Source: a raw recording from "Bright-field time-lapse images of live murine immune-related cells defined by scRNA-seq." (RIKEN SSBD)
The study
The depositors filmed single live mouse cells in bright field, then isolated each with an automated cell picker and assigned its type by single-cell RNA sequencing. One set covers three cell lines (T cell, leukemia, hematopoietic progenitor); the other covers primary CD4+ T, CD8+ T and B cells from blood.

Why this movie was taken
It is one of many recordings in a collection pairing label-free images with sequencing-defined cell types; it was not chosen for a particular event and may be uneventful. The cell is from the leukemia line, imaged in a mixture of the three lines (inferred from the file name). Greyscale transmitted light, one focal plane, 20x objective; brightness is optical contrast and depends on focus, not a reporter. 30 frames, 1 min apart, 0 to 29 min. The field is a 32 x 32 µm crop, enlarged 4x to 400 x 400 px (0.08 µm per pixel), with fixed contrast. The crop appears re-centred on the cell in each frame (inferred), so travel cannot be read from position. No treatment or control is recorded; medium, temperature and substrate are unknown.

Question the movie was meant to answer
What do the outline, internal texture and any surface extensions of this cell look like, and do they change over 29 min?

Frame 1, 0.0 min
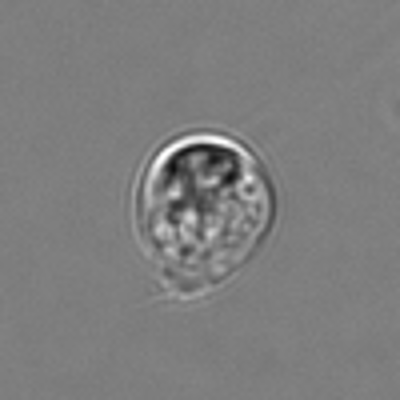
This murine leukemia cell is a single, non-adherent or weakly attached blood cell, and it begins the recording intact and already polarised. In cells of this kind, a contractile actin–myosin cortex under the plasma membrane holds the body round. Where the cortex weakens or actin polymerises locally, the cell bulges or extends protrusions, and where myosin contracts or the membrane stays attached, it can draw out a tail. The movie asks whether this cell, left apparently unperturbed, remodels its outline, interior and surface over half an hour.

Here the body is about 11 µm wide and 13 µm long, smoothly domed at one end and tapering at the other. From the tapered end a thin process a few micrometres long trails into the medium, probably a retraction fibre or filopodium-like extension. A second, very faint straight line runs outward from beside the dome for about 10 µm or more; it could be a long retraction fibre or membrane tether, though one frame cannot show that it is attached. Either end could therefore be the rear.

The margin is sharp around the dome and fainter at the taper, with no obvious blebbing. The cytoplasm is coarsely granular, with a ring-like body near one flank that is probably a vesicle or vacuole. No nuclear border can be distinguished confidently, and the strong contrast beneath the dome may partly reflect cell thickness and focus.

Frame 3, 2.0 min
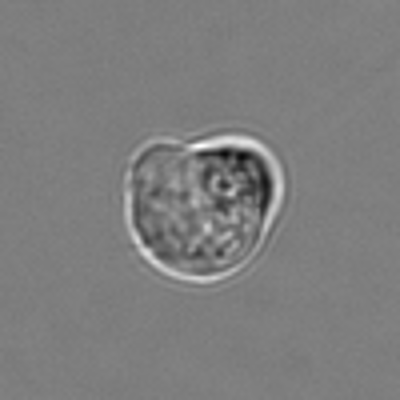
The cell is reshaping its surface from minute to minute while its dome stays in place, probably by switching local actin assembly and cortical contraction on and off around a held rear. By 1 min the trailing process was gone, which argues against the slow advance I suggested earlier, and a thin, organelle-poor flap about 3 µm long projected from one flank. By 2 min the cell no longer bears a separate flap: that side is a broad, rounded lobe filled with granular cytoplasm, meeting the strongly contrasted region at a one-sided notch.

Against the fixed background texture, the dome's margin has held to within about half a micrometre since the start, while the rest of the body has swung sideways round it by a few micrometres. The cell is therefore not rolling freely; the faint line still running out from the dome could be the fibre that holds it.

The cell may have pushed cytoplasm into the protrusion, as amoeboid leukocytes do, or withdrawn it and bulged nearby. The flap's irregular, veil-like edge resembles a ruffle or pseudopod more than a spherical bleb, though one-minute sampling cannot settle this. The notch could be a contracted cortical band or a fold; alone, it is not evidence of division.

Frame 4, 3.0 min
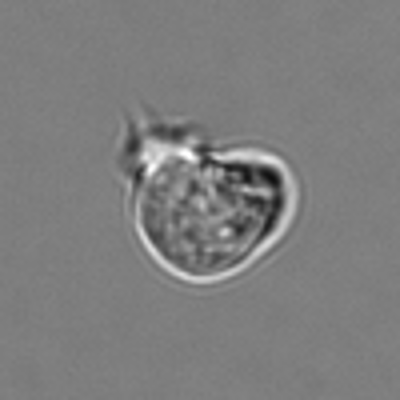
The cell has thrown out a new protrusion within a minute, supporting the idea of repeated bursts of local actin assembly. It rises from the granular lobe, right beside the notch, where the margin was smooth at 2 min. It spans about 6-7 µm of the margin and reaches roughly 3-4 µm outward, with a ragged edge and one or two pointed corners. This resembles a folded ruffle, probably built by branched actin with bundled filaments in the points; a pressure-driven bleb would usually be smooth and rounded. Its blurred, high-contrast folds suggest that part of it lifts out of the focal plane. Debris touching the cell is a less likely alternative.

The opposite, strongly contrasted end keeps its smooth margin, so protrusion is confined to one side, as in a polarised leukocyte. That end also stays where it was against the background, so the ruffle has not yet carried the cell forward. The notch persists beside the ruffle without becoming a furrow around the body. The ring-like body is no longer recognisable; internal movement or a focus change could explain that.

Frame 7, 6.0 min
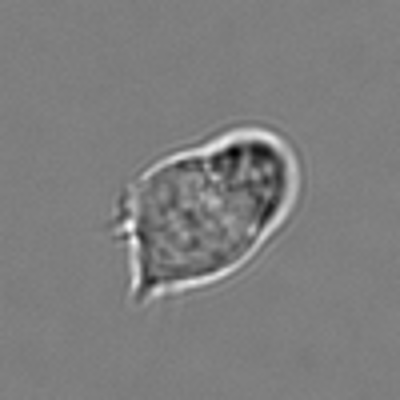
The cell withdraws one protrusion and builds another at the same end, so its actin-driven protrusive activity keeps recurring within a persistent front-like pole. By 4 min the folded ruffle has gone and the outline is a nearly smooth oval. At 5 min a thin, pleated veil reaches several micrometres beyond the granular body. By 6 min that end has become a broad, straight-edged front with one sharp corner and a small ragged tuft, backed by granular cytoplasm almost to its margin. The cell has probably moved cytoplasm into the space the veil opened, or pulled the veil back while stretching; either way it is now about 17 µm long.

The opposite dome stays smooth and has narrowed behind a shallow waist, now visible on both sides. Its margin remains within about a micrometre of where it was at 3 min, so the cell lengthens by extending away from a held end. This favours the dome over the first tapered end as a uropod-like rear, and myosin contraction at the waist could squeeze cytoplasm forward. The unequal, dissimilar ends argue against cytokinesis.

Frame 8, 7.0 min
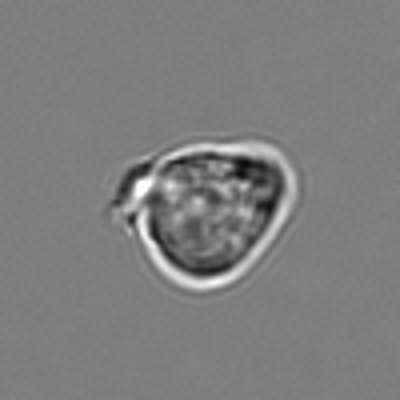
The cell has pulled in its broad front and rounded up, while protrusion continues in a narrower patch of the same end. Its long axis shortens from about 17 to 13-14 µm within a minute. The straight edge and sharp corner give way to a smooth, curved margin, as expected if cortical tension overcame the spreading force or a weak attachment at the corner let go. The stronger contrast inside may mean the body is thicker as it rounds, though focus could contribute.

Where the ragged tuft stood, the cell now bears a folded flap reaching about 3 µm outward. The tuft has probably enlarged through new actin assembly, but retraction of the surrounding front could also have gathered slack membrane into this fold.

The waist has nearly disappeared, leaving only a faint dip on one side, so any contraction there was transient. That further weakens cytokinesis. The dome is blunter, yet its margin has hardly moved, so its knob shape can relax while the rear keeps its place.

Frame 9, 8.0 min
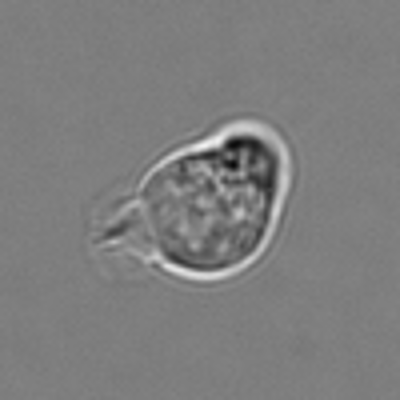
The cell is polarising again: it spreads a thin protrusion at its front-like pole while the opposite dome narrows. The compact folded flap has given way to a pleated veil about 4 µm long, rooted across roughly 5 µm of the margin and drawn to a point. Granules stop at a faint line across its base, so the veil is organelle-poor, as expected if a dense actin meshwork fills it and excludes organelles. Actin assembly probably extended it, though the old flap may simply have unfolded or tilted into focus.

The dome has become a knob about 5 µm wide, with a distinct notch on one side and only slight flattening on the other. The waist I called transient is therefore better described as recurrent. The knob's tip does not advance over this minute, so it has been carved out by its flank drawing in, and not by pressure pushing the dome outward. Repeated myosin contraction there would fit a uropod-like rear that tightens and relaxes, although forward flow of cytoplasm alone could thin the flank. The cytoplasm nearer the veil has lower contrast, perhaps because that part has flattened.

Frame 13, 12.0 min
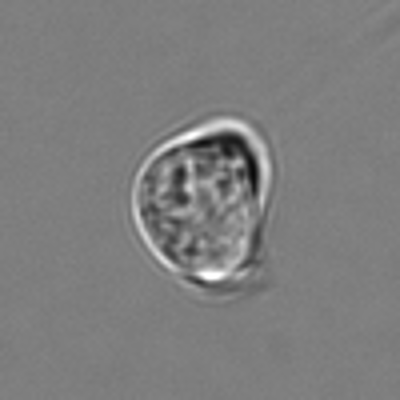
The cell runs through another extension-and-rounding cycle, while its protrusive zone shifts around the margin and its dome stays put. At 9 min it stretches to roughly 16-17 µm, with a smooth, low-contrast front where the pointed veil had been and a very faint sheet reaching about 2 µm further. Actin-driven spreading with cytoplasm flowing in behind would fit this thin leading region. A minute later the granular body draws back from a pleated veil, and by 11 min the cell is a compact oval with only a narrow rim at that end, as expected if cortical tension again outweighs spreading.

By 12 min the cell carries a low, ragged fold on the neighbouring flank, well around from the 8 min veil. Protrusive activity may be travelling laterally, as actin waves do in other amoeboid cells, with the body also swinging about its rear. My "persistent" front-like pole is therefore better called a broad, mobile zone.

From 9 min a fine straight line can again be seen leaving the dome, and by 12 min it reaches more than 10 µm into the surroundings, where it keeps its place. It is probably a retraction fibre or membrane tether that anchors the rear. In migrating T cells whose rear adhesions fail to turn over, a firmly attached trailing edge likewise holds back an active front (PMC2994845). The waist is shallow at 9 min and lost by 11 min, with no sign of division.

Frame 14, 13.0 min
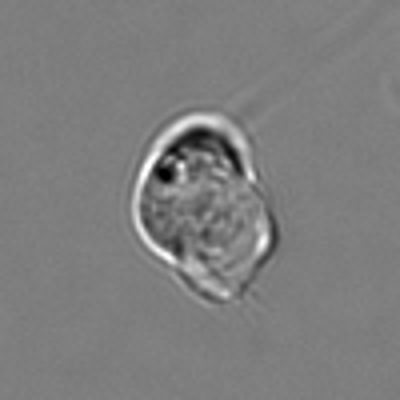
The cell spreads again, replacing the ragged fold with a broad, angular front. The body lengthens from about 14 to 15 µm, and its flank now bulges to a rounded shoulder before narrowing to a blunt tip. Fine-grained cytoplasm nearly fills this front, so cytoplasm has probably moved in behind new actin assembly, although the old fold may simply have unfolded. Lower contrast through the middle fits local thinning, with focus as an alternative. Hair-like extensions of 1-2 µm at the tip could be filopodia or retraction fibres from a weak attachment.

The fibre at the rear is now at its clearest, running straight from beside the dome for at least 14 µm in the direction away from the new front. That is where a trailing tether would lie if the front were pulling against an anchored rear. The notch returns on one side where the smooth dome meets the front, as expected if cortical contraction recurs there; it still does not encircle the cell. Beneath the dome, a compact, strongly contrasted body about 1.5 µm wide lies close to an elongated patch seen a minute earlier. It is probably a vesicle or droplet that rotated or came into focus, rather than a newly formed organelle.

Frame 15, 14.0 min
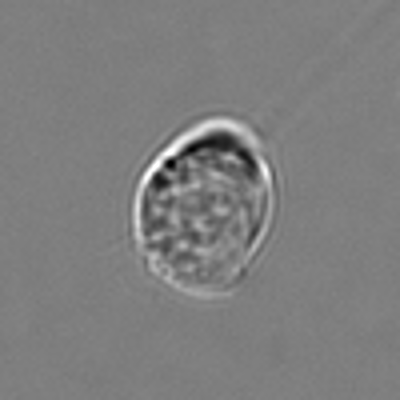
The cell has drawn in its angular front and returned to a compact oval, so the latest spread lasted no more than a couple of minutes. Cortical tension probably overtook actin-driven spreading, or weak attachments at the tip let go. The shoulder, blunt tip and hair-like extensions have been replaced by a smooth, curved margin, while the body shortens only from about 15 to 14 µm. Coarse granules now extend through most of the former front, as expected if the thin region thickened and organelles moved back into it, though a focus shift could also sharpen them.

The notch has disappeared with the front, again linking it to the spreading phase rather than to division. The dome is now more peaked, with one flank flattened, perhaps from uneven cortical tension or a slight roll. Beside that flank, two dark bodies about 1 µm across lie where one compact body was; rotation separating overlapping vesicles is more likely than one splitting.

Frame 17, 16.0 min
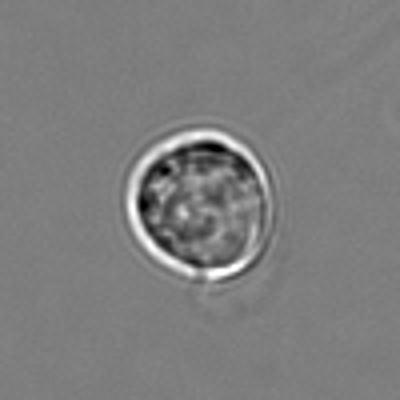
The cell rounds up further, as expected if cortical tension now dominates over spreading, yet it does not stop protruding. At 15 min it is still an oval, about 14 µm long, but its granular end has swung round to the neighbouring flank and gained a smooth, strongly contrasted margin. By 16 min the cell is nearly circular, about 11 by 12 µm, with the peaked dome flattened to a low bump. The smaller outline and stronger rim suggest a thicker, more spherical body, though focus may contribute to the contrast.

A faint, organelle-poor veil now extends about 3 µm from the end opposite the dome, where the rim has a small break. It is probably a thin actin-filled sheet, partly out of focus; membrane left behind during retraction is an alternative.

At 15 min a bright internal band separated the granular lobe from the rest, probably a fold or boundary between regions of different thickness. It vanishes within a minute without a furrow, arguing against division.

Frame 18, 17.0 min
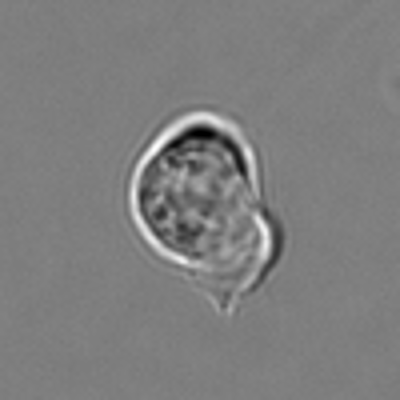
The cell repolarises within a minute of rounding up, extending from the site where the faint veil lay at 16 min. The veil is now a sharper, tapering sheet reaching about 4 µm beyond the granular body and ending in two fine prongs about 1 µm apart. New actin assembly has probably extended and stiffened it, with bundled filaments or folded edges forming the prongs, although part of the earlier veil may simply have come into focus. Its reappearance at the same place favours an actin-filled protrusion over membrane left behind by retraction.

Beside the veil, finely textured cytoplasm fills a rounded shoulder, while the coarser granules stay in the main body. The cell has probably pushed cytoplasm toward the new front, and the shoulder's altered edge contrast suggests it is thinner or lies at a different height. The opposite dome peaks again and the one-sided notch returns, strengthening its link with spreading. Cortical contraction could drive both, but the unconstricted opposite flank again argues against division.

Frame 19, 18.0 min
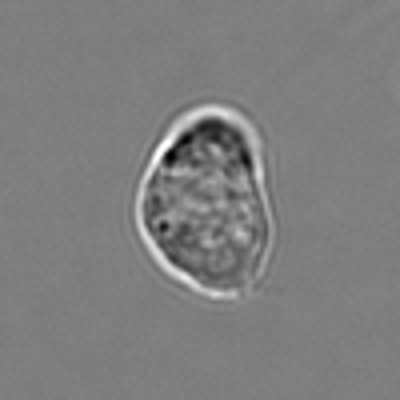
The cell clears its pronged veil within a minute but stays elongated, so this time it has not rounded up as it withdrew. Granular cytoplasm now reaches almost to the tip, and the body and remaining rim measure about 15 µm. Cytoplasm has probably flowed into the base of the veil while its outer part and prongs were pulled back or folded in, although tilting out of focus could hide some of it. A narrow, organelle-poor rim along the former shoulder, ending at a small break in the margin, may be the veil's remnant or a new edge.

The shoulder has flattened and the notch has relaxed into a shallow concavity, although the cell is still long. The notch therefore seems tied more to the bulging shoulder than to elongation, which weakens my case for local cortical contraction. Near the tip, a faint ring about 2 µm wide could be a vesicle newly in focus; identity with the earlier ring-like body cannot be established.

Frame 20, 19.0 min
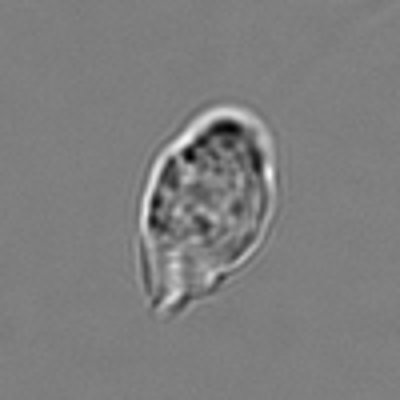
The cell builds a new veil within a minute, at the same pole but about 6 µm around the margin from the break left at 18 min. The veil is roughly 5-6 µm long, among the largest so far, and carries lengthwise pleats and a thick, pointed fold at its tip. Branched actin probably pushed it out, with bundled filaments or folded membrane making the ridges, though an out-of-focus sheet swinging into view could add to its apparent growth.

Coarse granules now stop at the veil's base, leaving a body about 11 µm long where they had almost reached the tip. They were probably excluded by dense actin or drawn back as the old front contracted. The former rim and break have given way to a smooth margin, so protrusion has shifted sideways again. The dome has kept its place meanwhile, so a swing of the body about its rear may account for part of this shift, but free rolling is unlikely.

The dome stays smooth, with a shallow one-sided indentation beside it and no furrow. The faint ring is no longer visible, so its identity as a vesicle remains unconfirmed.

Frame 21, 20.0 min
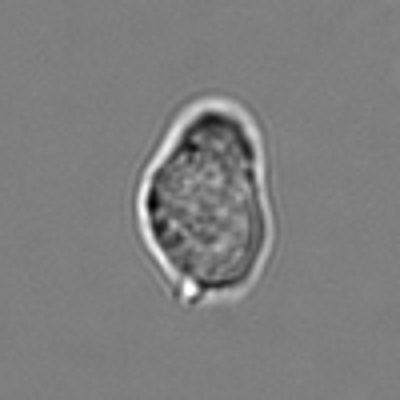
The cell replaces its large pleated veil with a rounded, granule-filled lobe within a minute, as it did after the pronged veil. The granular body lengthens from about 11 to 14 µm while total length hardly changes, so cytoplasm probably flowed forward into the veil's base as its outer sheet was withdrawn or folded. Full retraction followed by stretching of the body is an alternative. A compact, strongly contrasted nub about 1.5 µm across remains at one corner, near where the veil's thick tip lay; it is probably crumpled, actin-rich membrane, though a new small protrusion is possible.

The opposite dome narrows, and a shallow waist now indents both flanks, more clearly on one. Cortical contraction there could help drive cytoplasm forward, partly restoring the case I weakened at 18 min, but lobe expansion alone could shape it. The waist is far too shallow to be a cleavage furrow. Internal granules look finer and more even, from redistribution or a focus change.

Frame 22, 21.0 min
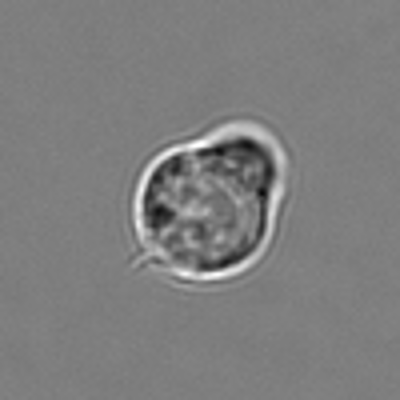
The cell has rounded up its granule-filled lobe while keeping the opposite dome as a distinct knob, as expected if cortical tension now outweighs spreading. The granular body shortens from about 14 to 12 µm, and the former front becomes a smooth, nearly circular margin. The waist still indents both flanks and is sharper on one, so the notch is not tied only to spreading or a bulging shoulder, as I proposed earlier. Local contraction at the knob's base is a stronger possibility, although a stiff structure inside the cell could also shape it. The indentation remains shallow and the two parts unequal, so nothing indicates division.

The nub has given way to a thin process about 2 µm long. Dome and protrusion site have turned the same way by roughly 30°, yet the dome's outer margin has stayed in place while the far end has swept sideways by several micrometres. The cell has therefore pivoted about an anchored rear, and has not rolled freely. The process is probably the nub's remnant, a retraction fibre or collapsed fold, though a new filopodium is possible.

A curved line inside could be part of the nuclear edge or a thickness boundary.

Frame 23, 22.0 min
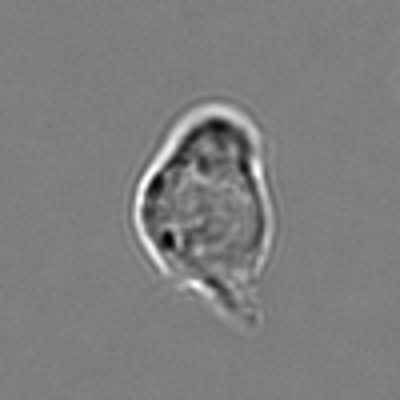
The cell polarises again, throwing out a large folded veil opposite the dome and stretching to about 18 µm, as long as it has been in this recording. Actin assembly has probably driven the sheet outward: it projects 4-5 µm beyond the granular body from a base about 6 µm wide, with a thick, strongly contrasted ridge along one edge and a ragged, thinner interior. The ridge could be bundled filaments or membrane folded out of the focal plane.

The dome and the dark bodies along one flank have turned the same way by roughly 25-30°, while the dome's outer margin has kept its place. The body has therefore swung back about its rear, reversing the previous minute's turn, as a cell held at one end would. Allowing for that turn, the thin process of 21 min would lie near the margin break at one side of the veil, so the new sheet probably arose beside it or absorbed it.

The knob has blended into a tapered shoulder, leaving a slight dip on one flank. That shows the knob is not held by a fixed constriction, and there is still no furrow. The interior is paler and finer-grained, consistent with flattening or a focus shift.

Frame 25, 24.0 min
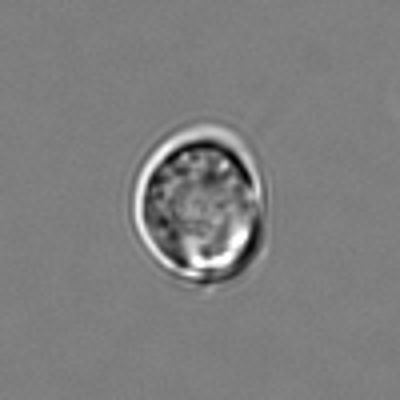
The cell withdraws its large veil and rounds up over two minutes, as expected if cortical tension again overtakes actin-driven spreading. It shortens from about 18 to 15 µm by 23 min, when only fine, wispy processes remain at one corner of the granular front, probably retraction fibres or collapsed folds. By 24 min the cell is a compact oval, about 13 by 10.5 µm. Its dome has broadened into the body and the waist is gone, so the knob depends on the cell's shape at the time and is not permanent.

At the former front, the cell now has a bright internal crescent bordered by a dark rim about 1 µm wide. Part of this margin probably curls or bulges out of the focal plane, perhaps as a folded remnant of the veil or a low new lobe; it recalls the 15 min band and gives no sign of a furrow.

Granules now surround a paler, finer-textured centre, which could be the nucleus, though no border confirms it.

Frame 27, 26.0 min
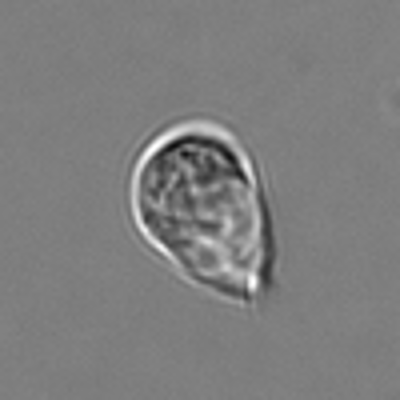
The cell repolarises from its compact oval, first extending a clear lobe and then filling that end with granular cytoplasm. At 25 min the lobe is about 4 µm wide and reaches 3-4 µm beyond the granular body, from about the middle of the margin that the 24 min crescent lined. Unlike the earlier pleated veils it has a smooth, rounded edge, so a pressure-driven bleb is a real possibility, although its faint contrast also fits a thin actin-filled sheet partly out of focus. Blebs grow within tens of seconds (PMC9337749), so one-minute sampling would miss the expansion that could tell them apart.

By 26 min the cell is a teardrop about 15-16 µm long, with granules almost to its tip. Cytoplasm has probably flowed into the lobe's base while its outer part was pulled back or folded, leaving fine wisps and a small bright spot. The crescent narrows to one flank, then disappears, which fits a fold or low lobe being taken up by spreading, though focus could contribute.

A ring about 2 µm wide near the tip resembles the 18 min one, perhaps a vesicle. The dome stays smooth, with no furrow.

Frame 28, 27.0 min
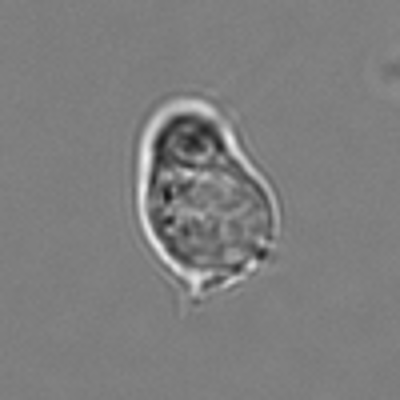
The cell reverses its taper within a minute: the dome narrows to a knob about 6 µm wide while the opposite, pointed end swells into a broad front. Total length stays near 15 µm, so cytoplasm has probably been redistributed toward the front rather than the whole cell stretching. Contraction around the dome could have squeezed it forward, in keeping with a uropod-like rear, although relaxation of the old tip or a slight roll could contribute.

Granules now stop at a curved line just short of the front, leaving a rim about 1-1.5 µm wide that is probably a low actin-rich sheet or fold. At one corner a pointed spike with a faint extension reaches roughly 2 µm outward, and a small crumpled spot marks the other.

The knob holds a ring-like body about 3 µm wide, larger than the earlier rings and perhaps a vacuole or stacked organelles. A curved line crosses the knob's base, but only one flank is clearly concave, so this is probably an internal boundary, not a furrow.

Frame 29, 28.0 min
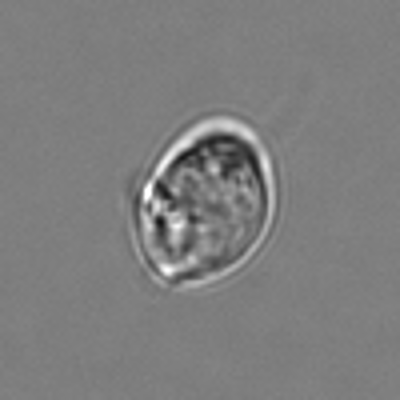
The cell rounds up again, as expected if cortical tension overtakes the latest spread. It shortens from about 15 to 13-14 µm, the knob broadens back into the body, and the concave flank becomes convex. The corner spike and the rim beyond the granules have gone.

One flank now carries a patch about 6 µm long with strongly contrasted bright and dark streaks, bounded by a bright spot at each end. Its outer edge is faint and smooth, so it is probably a low lobe or folded-back sheet seen partly face-on, like the 24 min crescent. The dome has turned by roughly 30° while its outer margin stayed in place, so the body has swung about its rear again. A faint process about 4 µm long leaves the dome where the earlier fibre ran and ends in a blur, possibly a remnant of that fibre leaving the focal plane. The patch lies further round from the old front than the swing explains, so protrusive activity may also have shifted sideways. The dark streaks could be fold edges or the earlier flank bodies.

The ring-like body and the curved line across the knob's base are both gone. The line's loss without any constriction supports an internal boundary over a furrow, and the ring may have been a transient arrangement of organelles rather than a stable vacuole.

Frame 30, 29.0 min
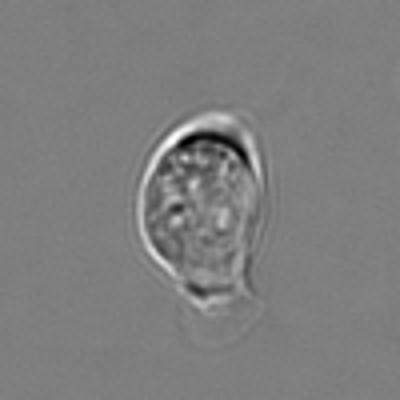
The cell ends the recording by polarising once more, spreading a thin sheet from the end opposite the dome within a minute of rounding up. The granular body lengthens from about 14 to 15-16 µm and tapers toward a sheet about 6 µm wide that reaches 3-4 µm further. The sheet is faint, smooth-edged and free of visible organelles, probably a flat actin-filled lamella, though a bleb is possible. A contrasted ridge across its base may be a fold or the edge of the thicker cytoplasm.

The streaked flank patch has gone, leaving a smooth margin. It may have unfolded into this sheet, which arises near the patch's lower end, or turned out of view. The dark arc beneath the dome has sharpened, perhaps because the rear has thickened, or through focus.

Over 29 min this cell repeatedly spread and rounded up, reshaping its surface within a minute, with no furrow. Its dome hardly moved over the background, by well under a micrometre in most minutes, while the opposite side advanced, withdrew and swung from side to side. All that protrusion therefore produced almost no travel: the body's centre ended about 2 µm from its start and never strayed more than about 4 µm. The cell was probably held at its rear, most likely through the fine fibre seen at the dome.

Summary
This leukemia cell repeatedly spreads and rounds up around a rear that stays in place. Actin assembly probably pushes out thin, organelle-poor veils, and cortical actin–myosin tension probably restores the compact shape; neither was labelled. The cell began as a tapered oval with a fine trailing process (0 min). Protrusions then appeared and vanished within about a minute: a folded ruffle (3 min), pointed or pronged veils (8, 17 min), large pleated or ridged veils (19, 22 min) and a smooth, faint sheet (29 min). The cell rounded up in between (7, 11, 16, 24, 28 min), ranging from about 11 × 12 µm (16 min) to 18 µm long (22 min). Several times, granular cytoplasm occupied the protruding end a minute after a veil opened (6, 18, 20, 26 min), probably by flowing forward. Protrusions stayed on the side away from a smooth dome. Against the background texture the dome's margin varied by only about 0.35 µm, while other parts of the margin varied by up to about 2 µm and the body swung about the dome (1, 21, 22, 28 min). A fine straight fibre ran from the dome for more than 10 µm (faint at 0-2 min, clearest at 12-16 min), probably a retraction fibre or tether. The cell's centre never strayed more than about 4 µm. A shallow waist came and went beside the dome without becoming a furrow.

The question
The movie answers this clearly for outline and extensions, and partly for texture. The outline alternates between compact ovals (14, 24 min), a near-circle (16 min) and elongated or waisted forms (8, 22, 29 min). At the front, extensions are mostly thin veils and folded sheets reaching 3–6 µm, sometimes with points, prongs or fine processes (8, 17, 19, 22 min); fainter, smoother-edged ones appear at 9, 16, 25 and 29 min, and some could be blebs. At the rear there is one longer-lived extension, the fibre. Front extensions change within a minute; the dome changes shape but hardly moves. The interior is granular, with transient rings and dark bodies, coarser at 0 min and paler and finer at 22 min. Focus, thickness and turning confound those differences, and no nuclear border is certain. One cell cannot define its line.

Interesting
1. The dome stays put while the front works around it, and a fibre leaves it. This looks like a uropod anchored to the dish or to something beyond the field, so that protrusion gives swinging instead of travel. In T cells whose rear adhesions fail to turn over, an attached trailing edge restrains the front in a similar way (PMC2994845). I am confident that the dome is nearly stationary, and moderately so that the fibre holds it, since the line is faint and its far end is out of view. Cutting the fibre with a laser, or labelling membrane and integrins, would test it.

2. Veils often precede granular filling of the same end (5–6, 17–18, 19–20, 25–26 min). The sheet may open space that cytoplasm then enters. I am moderately confident in the sequence but less so in flow, since retraction followed by stretching could look alike. Filming every few seconds with F-actin and organelle markers would test it.

3. Smooth-edged extensions (25, 29 min) differ from pleated veils, so the cell may use both pressure-driven blebs and actin-filled sheets. My confidence is low: the smooth, faint sheet of 16 min was followed a minute later by a pronged veil at the same site, so focus alone can make a sheet look smooth. Membrane and F-actin imaging in focal stacks, with Arp2/3 or myosin inhibition, could separate them.

